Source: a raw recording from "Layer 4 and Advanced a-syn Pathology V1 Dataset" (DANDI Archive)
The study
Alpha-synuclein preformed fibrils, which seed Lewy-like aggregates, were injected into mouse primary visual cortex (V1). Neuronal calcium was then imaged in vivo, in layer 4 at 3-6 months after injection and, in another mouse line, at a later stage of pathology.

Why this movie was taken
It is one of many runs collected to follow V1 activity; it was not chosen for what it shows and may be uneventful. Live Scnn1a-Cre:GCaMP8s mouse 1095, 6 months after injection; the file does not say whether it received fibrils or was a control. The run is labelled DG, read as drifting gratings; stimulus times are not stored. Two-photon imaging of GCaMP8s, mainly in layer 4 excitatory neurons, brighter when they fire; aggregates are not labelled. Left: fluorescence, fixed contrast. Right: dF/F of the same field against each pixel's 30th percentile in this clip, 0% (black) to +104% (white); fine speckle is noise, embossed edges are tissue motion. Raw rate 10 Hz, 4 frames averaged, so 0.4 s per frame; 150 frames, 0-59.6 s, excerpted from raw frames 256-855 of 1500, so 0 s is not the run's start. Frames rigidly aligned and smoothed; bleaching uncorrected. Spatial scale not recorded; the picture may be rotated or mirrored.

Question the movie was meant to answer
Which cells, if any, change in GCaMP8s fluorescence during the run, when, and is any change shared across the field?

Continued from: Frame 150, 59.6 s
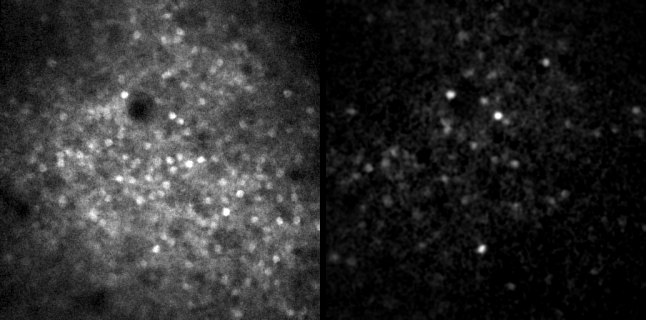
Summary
Layer 4 excitatory neurons receive thalamic visual input. Spiking admits calcium and brightens GCaMP8s, and the signal falls as calcium is cleared. Here small, changing subsets of neurons fired against a mostly quiet population. Scattered cells rose within about a frame of one another near 5.6, 21-22, 37-38, 48 and 57-58 s, with lulls near 5.2, 17-20, 30 and 36 s. Ensembles usually broke up cell by cell.

Some neurons gave brief transients. Others stayed up for seconds, probably through sustained spiking: the neuron below the vessel group (5.6 to about 15 s and again about 21-28 s), a mid-field neuron (about 33-51 s, fluctuating) and a vessel-flank soma (48.4 s to the end). In mouse V1, GCaMP8s falls by half in a median of 0.14 s after a visual response (PMC10060165), so clearance alone does not explain such plateaus or the declines of 1-2 s.

The neuropil rose and fell repeatedly, often with recruitment. From 28 s on, its lows (about 29, 32.4, 36, 39.2, 43.6, 47.6, 51.6 and 56 s) are 3-4.5 s apart, and both the diffuse signal and the somatic onsets show a rhythm of about 4 s. Four of five other grating runs from this dataset, from three mice, show the same 4 s rhythm in their diffuse signal. Tissue movement dominated at 3.6 s and contributed around 6.4-8.8 s; most later collapses occurred with somata fully sharp. Shared drive from repeating gratings is therefore the likeliest cause of the rhythm, but without stimulus times it remains an inference.

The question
Partly answered. Many individual somata clearly change: vessel-side edge and upper-field neurons at 16.0 s, the mid-field neuron and the elongated source near the vessel at 35.6 s, vessel-flank, mid-field and upper-corner neurons at 49.2 s, and vessel-border, vessel-flank and lower-field neurons at 59.6 s. Onsets sometimes cluster across separated cells, but no somatic response spans the field. The diffuse signal is what the field shares (low at 35.6 s, raised at 49.2 s). It is probably partly neuropil calcium, since it is sometimes confined to one side and quiet somata rise less than neuropil. In layer 2/3 of V1, neuropil also responds to gratings more reliably than somata do (PMC5519560). But the vessel lumen brightens in proportion, so out-of-focus light, overall brightness and focus are mixed in.

A neuron active for most of the clip would have a raised baseline and look quiet in dF/F. Without stimulus times or treatment, no change can be assigned to a particular grating or to pathology.

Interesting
1. A rhythm of about 4 s links the diffuse signal and somatic onsets. It could be the stimulus cycle, or arousal or breathing-related movement at a similar period. That it is present is fairly certain (in this run it is clearest in the second half), and its recurrence across mice favours the stimulus; the cause is not shown. Aligning the full run to the stimulus log, and imaging with a blank screen, would decide.

2. Several neurons active in the first 3-4 s, among them the vessel-border, lower-field and upper-margin cells, are active again at 48-60 s and mostly silent between. They may share tuning or input. However, the fine structure of quiet tissue at the end also matches the start slightly better than the middle, so a slow focal drift that returned could bring the same cells back. Confidence in a shared response is low. Correlating all cells over the full 1500 frames, with a z-stack to track focus, then repeating known orientations, would test it.

3. One lower-patch soma is the brightest in the field throughout, yet is silent for most of the clip; its one clear event is a rise to about 70% near 30.4 s. It could have high sensor expression or raised resting calcium; near-continuous firing is harder to reconcile with a clean transient. The brightness is certain, the explanation open. A calcium-insensitive reference fluorophore, lifetime calcium imaging and later aggregate staining would help distinguish expression, calcium handling and pathology.

